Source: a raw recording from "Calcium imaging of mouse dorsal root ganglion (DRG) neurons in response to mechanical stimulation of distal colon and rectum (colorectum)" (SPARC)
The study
Mouse colorectum, spinal nerves and dorsal root ganglia (DRG, T12 to S1) are kept alive ex vivo, still connected, in 32–34°C Krebs solution. The colorectum is distended, sheared by fluid flow, then perfused with chemicals, to find which ganglion neurons respond and where they lie.

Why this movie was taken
One of many recordings surveying ganglia and stimuli, not chosen for its content. It shows the T12 ganglion of a female mouse, 19.7 weeks, zymosan group (not explained in the record). The file name indicates mucosal shear (20–30 ml/min in the protocol). VGLUT2 sensory neurons express GCaMP6f (brighter when calcium rises); few serve the colon. Top: widefield fluorescence, reduced in size. Bottom: same field, aligned, each spot's rise over baseline relative to its surroundings (black none, white 4%), lightly smoothed; it hides field-wide changes, and focus shifts, movement or debris can light it up. Rings or crescents during shifts are probably dust. 175 frames, listed as 0–34.8 s, one kept in 12, so brief events may be missed. The record's frame rate and pixel size do not fit this file; scale and stimulus onset are not recorded.

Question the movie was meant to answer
Do any neurons in this ganglion change calcium during colorectal shear, and if so, which and when?

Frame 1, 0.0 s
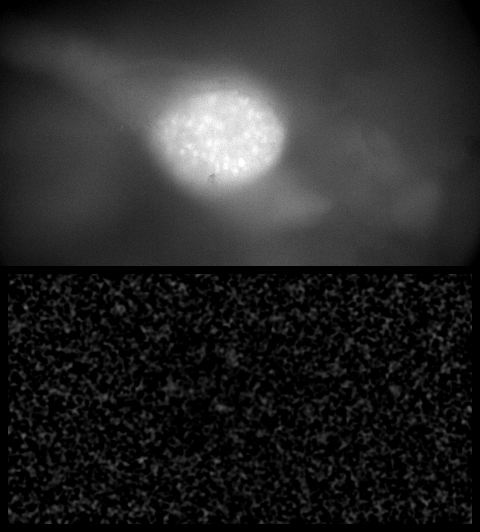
The T12 ganglion holds the cell bodies of sensory neurons whose single axon splits, one branch running out to peripheral tissue and the other into the spinal cord. The ganglion is the bright oval packed with round somata, and the paler bands tapering away on both sides are probably the spinal nerve and dorsal root. The few neurons here that serve the colon would reach it through the splanchnic nerves. When flow shears the mucosa, mechanically gated channels in their endings should depolarise the terminal. Spikes that travel to the ganglion and invade the soma open voltage-gated calcium channels, and GCaMP6f brightens within tens to hundreds of milliseconds, then fades more slowly. The experiment asks whether any soma makes that report.

For now the ganglion appears to be at rest. Some somata stand out from their neighbours, but a single frame cannot separate strong GCaMP6f expression or sharper focus from high calcium, and out-of-focus cells add a shared glow. The change map carries only fine speckle across ganglion and background alike; a few faint patches over the ganglion are too weak to call cells. No neuron is identifiably active, and whether shear has begun is unknown.

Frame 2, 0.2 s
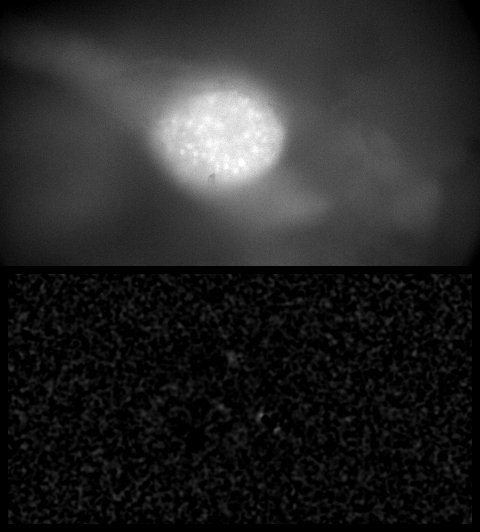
One soma near the ganglion's edge, on the side of a nerve band, may be giving a small calcium rise. A compact patch, roughly the width of a cell body, brightens there between 0.0 and 0.2 s by about 1.6% relative to the tissue around it, while the ganglion as a whole does not move measurably. A few spikes invading the soma and opening its calcium channels would look like this. One sample cannot show a decay, so the event stays provisional.

Just beside it lies a small dark spot, and beyond that a thin bright mark on the ganglion's border. The dark spot means only that this place is dimmer now than its own baseline; the border mark is narrow and not cell-shaped, so a slight shift of a sharp edge is its likelier cause.

Two faint patches, one near the ganglion's border and one near its centre, lie about where they did at 0.0 s and have not grown. They could be slightly raised resting calcium or focus differences. Nothing yet ties any of this to shear.

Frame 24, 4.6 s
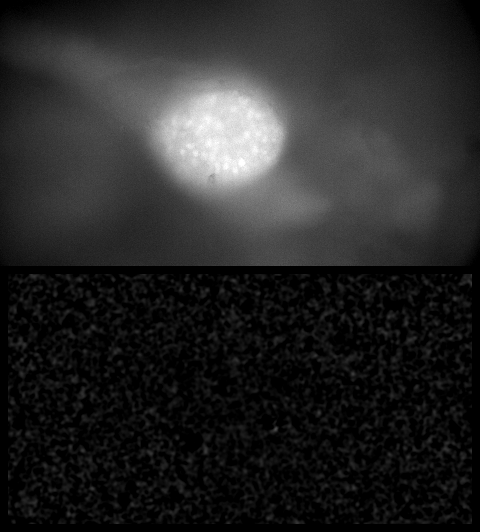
Two cells side by side near the nerve-band edge change calcium here. The soma that brightened at 0.2 s is back at its baseline by 0.8 s, then rises again at 2.6 s by about 2.4% and falls within a few tenths of a second. In lumbosacral ganglia imaged this way, one action potential usually lifts GCaMP6f by over 3% and the signal clears in 1–2 s (PMC6513768). With out-of-focus glow diluting it, one or a few spikes would explain each event.

Beside it, a smaller point behaves differently. It cannot be told from its surround at 0.0–0.4 s, brightens in place from about 0.6 s, and stands roughly 8% above the adjacent tissue by 2 s, easing to about 7% by 4.6 s. Neighbouring somata keep their contrast and the ganglion does not shift, so a focus change is unlikely. Continued firing could hold calcium in a small cell or process at such a plateau; a fluorescent speck settling there is the main alternative. The change map hides this rise because the point only climbs towards its own baseline.

The patch at the ganglion's opposite border wanes slowly and unevenly, which fits focus drift. Whether shear has begun is unknown.

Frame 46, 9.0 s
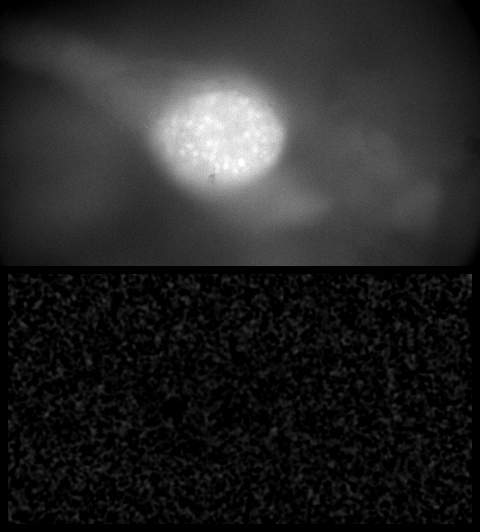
The intermittently active neuron falls silent from 4.6 to 9.0 s: its soma stays within the noise, with no rise that builds and decays. Its small bright neighbour holds about 7% above the adjacent tissue throughout, neither growing nor clearing. Such a plateau could mean that calcium still enters that cell as fast as pumps and mitochondria remove it, though a settled speck would look equally steady. The two differ although they touch, so whatever drives one is not simply driving the other.

The small mark at the ganglion's edge strengthens briefly around 6.8 s and is gone by 9.0 s. That coming and going fits slight movement of a sharp border better than a firing neuron.

A roughly soma-sized dark patch appears near the opposite border at about 8 s and is displaced by 9.0 s. A neuron whose calcium fell would dim in place, so drifting debris is more likely.

No other soma is recruited. That would not be surprising even during flow: tracing finds only scattered T10–T12 neurons supplying the mouse distal colon (PMC11263295), and not all of those need be shear-sensitive.

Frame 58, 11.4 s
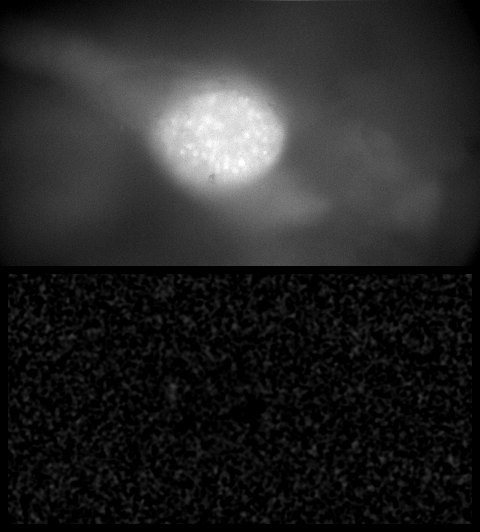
The neuron near the nerve-band edge fires again, giving two separate calcium transients 1 s apart. Its soma brightens by about 2.1% at 9.8 s, returns to baseline by 10.2 s, and brightens by about 2.5% at 10.8 s. Each rise takes one or two samples and clears within about 0.4 s, in the same place and with the same compact outline as its transients at 0.2 and 2.6 s. Spikes opening channels across the cell body, followed by quick calcium clearance, explain this well; the ganglion does not shift at these moments and nearby somata stay flat. The irregular spacing suggests sparse spiking rather than a volley.

The small bright cell next to it holds its plateau, now nearly 8% above its surround, through both events. The pair is therefore not firing as one unit.

The dark patch slides across more than half the ganglion's width in 2.4 s and has not reached the firing soma at 9.8 or 10.8 s. It is probably material drifting in the bath. A faint patch near the border it came from appears at 11.4 s; whether it builds and decays is not yet clear. None of this has a known relation to shear.

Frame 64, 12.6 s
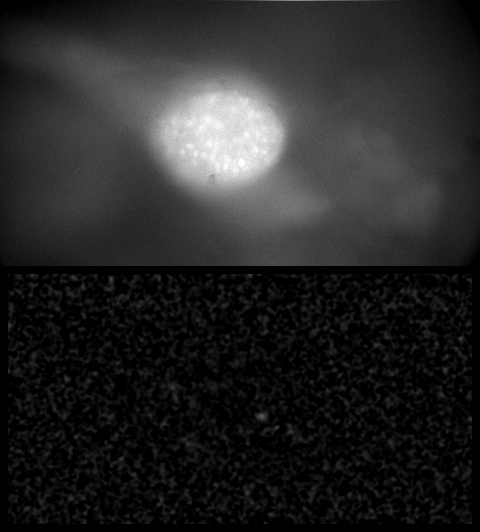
The same neuron near the nerve-band edge fires once more. Its soma is at baseline at 12.4 s and about 2.7% brighter by 12.6 s, the steepest rise it has shown, in the place that brightened at 9.8 and 10.8 s. The drifting shadow dimmed this spot until about 12.0 s, but the soma then sat at its baseline before rising, and its outline repeats the earlier transients. A fresh burst of one or a few spikes is therefore more likely than trailing debris.

The small bright cell beside it has also edged up, from nearly 8% to about 9% above its surround, although the passing shadow makes this step uncertain. If real, it would mean a slightly higher sustained calcium level.

The faint patch near the opposite border strengthens until 11.8–12.0 s, then fades to a trace by 12.6 s. Its rise is only about 1.5% and rides on slow drift, so it could be a weak transient in a deeper cell or unstable focus. No wider group of neurons joins in, and the timing of shear remains unknown.

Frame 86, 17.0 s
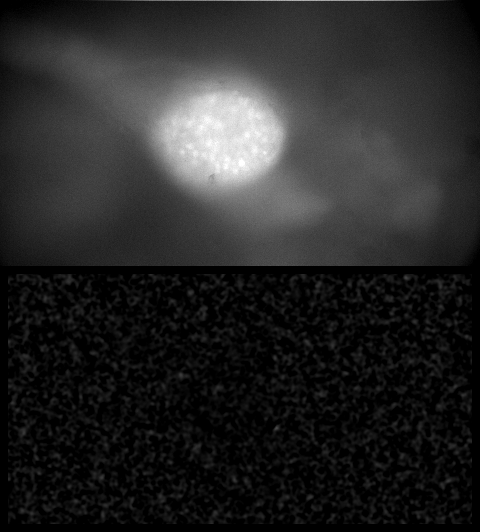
The neuron near the nerve-band edge completes its transient and then rests. From its peak at 12.6 s its signal falls to about 1.7, 1.0 and 0.4% at 12.8, 13.0 and 13.2 s, a smooth decay in place as calcium is pumped out and leaves GCaMP6f. That course, a rise within one sample and a fall over about half a second, is what a few spikes in one soma should give; neither drifting debris nor a focus shift explains why the same outline keeps recurring. The small flickers near it at 14.8 and 15.6 s stay within the noise.

The small bright cell next to it now stands about 10% above its surround and stays there to 17.0 s. Its neighbours keep their contrast, so this looks local, with slow or repeated calcium entry the favoured cause.

Two diffuse patches on the opposite side of the ganglion wax and wane between 13.4 and 16.6 s by about 1% and are weak by 17.0 s. Neither follows a clear rise and decay, so unstable focus is as likely as calcium. The edge mark also recurs without becoming soma-sized.

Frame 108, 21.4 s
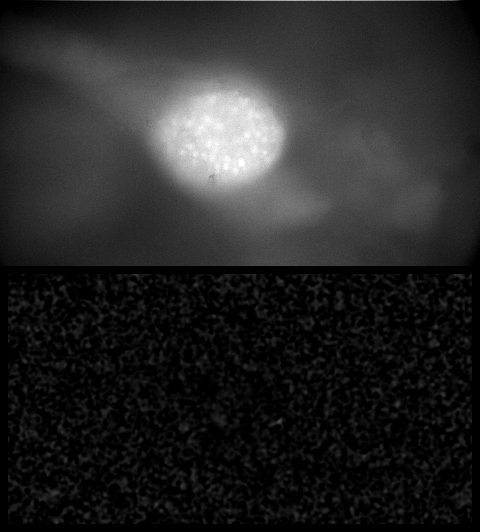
The neuron near the nerve-band edge fires again after about 5 s of quiet. Its soma brightens by about 2% at 18.0–18.2 s and is back at baseline by 18.4 s, in the same place and with the same compact outline as before. Sparse spikes arriving at irregular intervals would do this. The small bright cell beside it stays at about 9.5% above its surround and shows no matching jump, so the two are still not active together.

A faint, diffuse patch near the centre becomes visible from 20.0 s, but it rises by less than about 0.6% and has no sharp onset. A neuron lying below the focal plane could look like this; slow focus drift is equally plausible.

The edge mark beside the nerve band returns, strongest at 20.6–21.4 s, as a thin streak rather than a filled cell body. Its shape follows the ganglion's border, and the tissue has been creeping very slightly over these seconds, so a shifting bright–dark border explains it better than a firing soma. Nothing shows whether the single transient has any link to shear.

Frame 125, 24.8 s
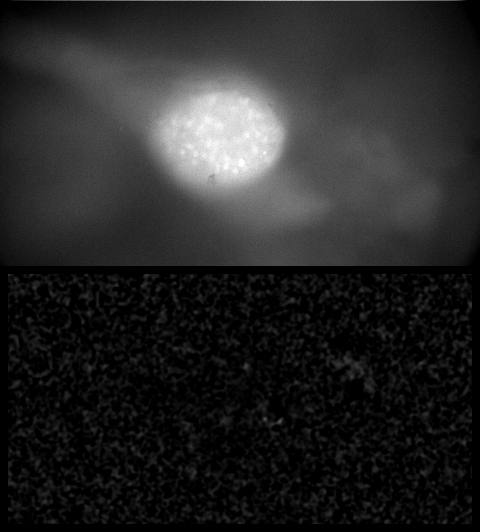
The small bright cell near the nerve-band edge steps up again. It holds 9.5–10% above its surround until about 23.0 s, then about 11.4% from 23.2 to 24.8 s, without moving. If this is calcium, the cell has been loaded for many seconds and now carries slightly more, as an increased firing rate could cause. The nearby border streak was already strong by 20.6 s, well before this step, so the two are not simply one event. Slow drift of the tissue could still lift a sharp-edged point by this small amount.

The neuron next to it, which fired at 18.0 s, stays silent. This keeps the two cells distinct: one giving brief isolated transients, the other a long plateau.

The faint central patch never develops a clear rise, so slow focus drift remains its likelier cause. A weak, slowly growing patch lies on a bright soma toward the opposite border. A diffuse patch outside the ganglion changes position between 23.6 and 24.8 s beside a dark area, so it is probably drifting material rather than active neurons. Shear recruitment remains undemonstrated.

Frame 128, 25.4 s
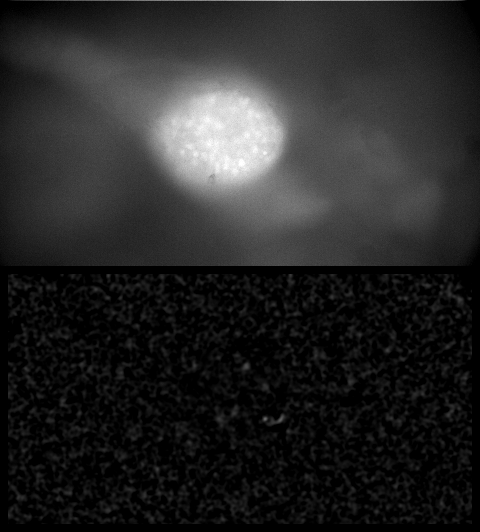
A second soma may be starting to signal. At 25.4 s a compact place farther along the same border, about a quarter of the ganglion's length from the nerve-band cells, rises by about 1.3% after being flat until now. It fills a cell-sized area rather than tracing an edge, as calcium entering one cell body would, but a single small sample cannot establish firing.

The small bright cell near the nerve-band edge keeps its raised signal, about 11.5% above its surround. Over the same 0.6 s the neighbouring streak lengthens and brightens into a curved line along the ganglion's border, almost joining it. Calcium in one soma would not draw out that border, so a slight shift there is likely and may account for part of the cell's latest small step, though not for its standing brightness.

The weak patch on a bright soma toward the opposite border is slightly clearer, but it has grown slowly by about 1% without an onset, so drift is at least as likely as calcium.

The diffuse patch outside the ganglion peaks around 25.0 s and is nearly gone by 25.4 s, consistent with passing material. Shear recruitment remains undemonstrated.

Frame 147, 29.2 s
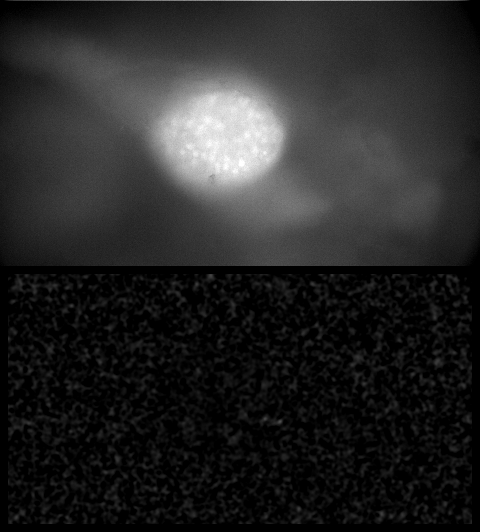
A second neuron fires repeatedly and gives the strongest spot on the change map so far. The soma that stirred at 25.4 s rises to about 2.5% at 26.6 s, falls to 0.7% by 27.2 s, climbs to 2.7% at 27.6–27.8 s, shows a lower peak of about 1.8% at 28.6 s, and is near baseline by 29.2 s. Its position is fixed, its outline compact, and its signal was flat for the preceding 25 s. Partly fused peaks like these arise when new spikes arrive before calcium from the last has cleared, so a burst of several seconds is the natural reading. Its rises are several times the noise and do not follow a shift of the ganglion.

The border streak and the weak patch toward the opposite border fade over the same seconds, as expected if a slight shift eased. The small bright cell near the streak stays 10–11% above its surround, so its brightness does not vanish with the streak. The neuron beside it remains silent.

A burst of this length is what a shear-sensitive afferent might give, but one cell firing without a known stimulus time could equally be active on its own.

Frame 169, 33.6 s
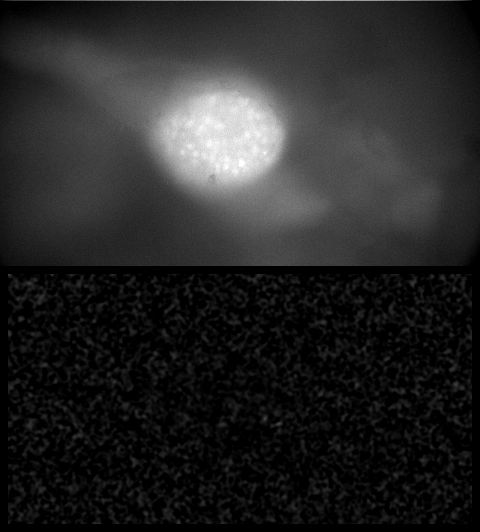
Two neurons fire in turn. The burst neuron resumes in the same place as before: its soma rises from about 29.6 s, peaks near 2.6% at 30.6 s, and is close to baseline by 31.4–32.0 s. Uneven steps on the way up suggest several spikes whose calcium partly summed. This belongs with its peaks at 26.6–28.6 s, making one loose burst of about 6 s rather than a new cell.

The neuron near the nerve-band edge then fires after about 14 s of silence, rising by about 2.2% at 32.2 s and fading within a second. Its compact outline repeats its earlier transients. It lies just inward of the small bright cell, which keeps its plateau of roughly 10% above its surround; the map partly merges the two. The border streak stays weak, so edge movement does not explain this event.

The two firing neurons are not active together here, and no cluster joins either. A diffuse patch on the ganglion's far side rises by about 1% at 30.6–33.0 s without a sharp onset; an out-of-focus cell or drift could cause it. Neither neuron's activity can be tied to shear without a stimulus time.

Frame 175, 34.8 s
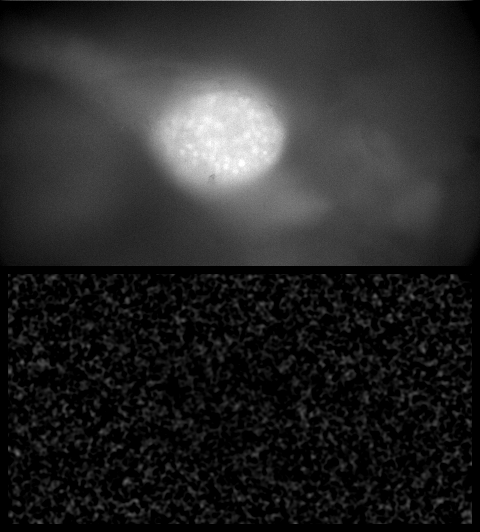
The neuron near the nerve-band edge fires a last time, confirming it as an intermittently active cell. Its soma is at baseline at 34.0 s, about 2.4% brighter at 34.2 s, and falls through 1.8 and 1.5% to baseline at 34.8 s. This rise and decay, at the place just inward of the small bright cell, match its earlier transients, including 32.2 s. A few spikes invading the soma, followed by calcium clearance, explain it; the border streak stays faint and the ganglion does not shift. The burst neuron farther along the border stays at rest, although stronger flicker across the map at 34.8 s could hide a weak remnant.

The small bright cell remains about 10% above its surround, so the rise it made in the first two seconds has lasted to the end. If that is calcium, it is the movie's one sustained response.

To the end, activity is confined to these few cells and no group is recruited together. Spiking in individual T12 neurons is well supported, but without a stimulus time it cannot be tied to colorectal shear.

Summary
The T12 ganglion houses sensory neurons whose axons link peripheral tissue to the spinal cord. Spikes invading a soma open voltage-gated calcium channels, so GCaMP6f brightens across that cell body and fades as calcium is cleared. Most somata stay quiet, but three places near one border change. An intermittent neuron near the nerve-band edge gives brief transients of about 2–2.7% at 2.6, 9.8, 10.8, 12.6, 18.0, 32.2 and 34.2 s, with a weaker one at 0.2 s; each clears within about a second. A second soma, about a quarter of the ganglion's length away, is flat until 25.4 s, then bursts until about 31.4 s, peaking at 26.6, 27.8 and 30.6 s. A small point touching the first neuron brightens from nothing to about 8% above its surround between 0.6 and 2 s, reaches 10–11% later and stays bright to the end. It may be a small cell with sustained calcium or, less likely, a lodged speck. The shadow crossing at about 8–12 s is probably drifting material, and the streak on the ganglion's border probably a slight shift.

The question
Partly. Yes, individual neurons change calcium: the intermittent neuron throughout, the burst neuron at 25.4–31.4 s, and probably the small bright cell from 0.6 s onward. Frames at 9.8, 10.8 and 12.6 s show the first, and 27.8 and 30.6 s the second; frames at 0.2 and 2.0 s compare the small cell before and after its rise. Compact fixed outlines, repeated rise and decay, and stable neighbours argue against movement or focus. No group is recruited. Whether any of this is a shear response is not answered, because stimulus onset is unknown. The intermittent neuron probably is not one: it fires in the same irregular way in two other recordings of this ganglion, one of them probably made during distension. The burst neuron and the small cell remain candidates, since neither shows a comparable sustained signal in those recordings.

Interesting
1. The intermittent neuron fires whatever the named stimulus, about 8 transients here, 12 in the distension recording and 5 in another shear recording. Ongoing activity is likely, with moderate to high confidence. In other work about 10% of lumbar DRG neurons were spontaneously active in control mice and 32% after hind-paw inflammation (PMC11017743), so zymosan is possible but not needed. Recording before any stimulus, then blocking the nerve between colon and ganglion, would show where the spikes arise.

2. The active cells do not fire together, even the two that touch; their fast changes are uncorrelated. In other work, nerve injury makes neighbouring DRG neurons fire in clusters (PMC12140901), and colonic inflammation increases gap-junction coupling among satellite glia (PMC4602093). I see no sign of such coupling here, with moderate confidence. Repeated shear with and without a gap-junction blocker, in zymosan and control animals, would test it.

3. The small bright cell is the only candidate for a sustained response, and it starts within the first second. In the distension recording the same place brightens for about 3 s, from roughly 27.5 s, then fades, which favours a cell over a speck. Confidence that it is calcium is moderate; that it is shear, low. A recorded flow onset, repeated trials and every original frame would settle both.

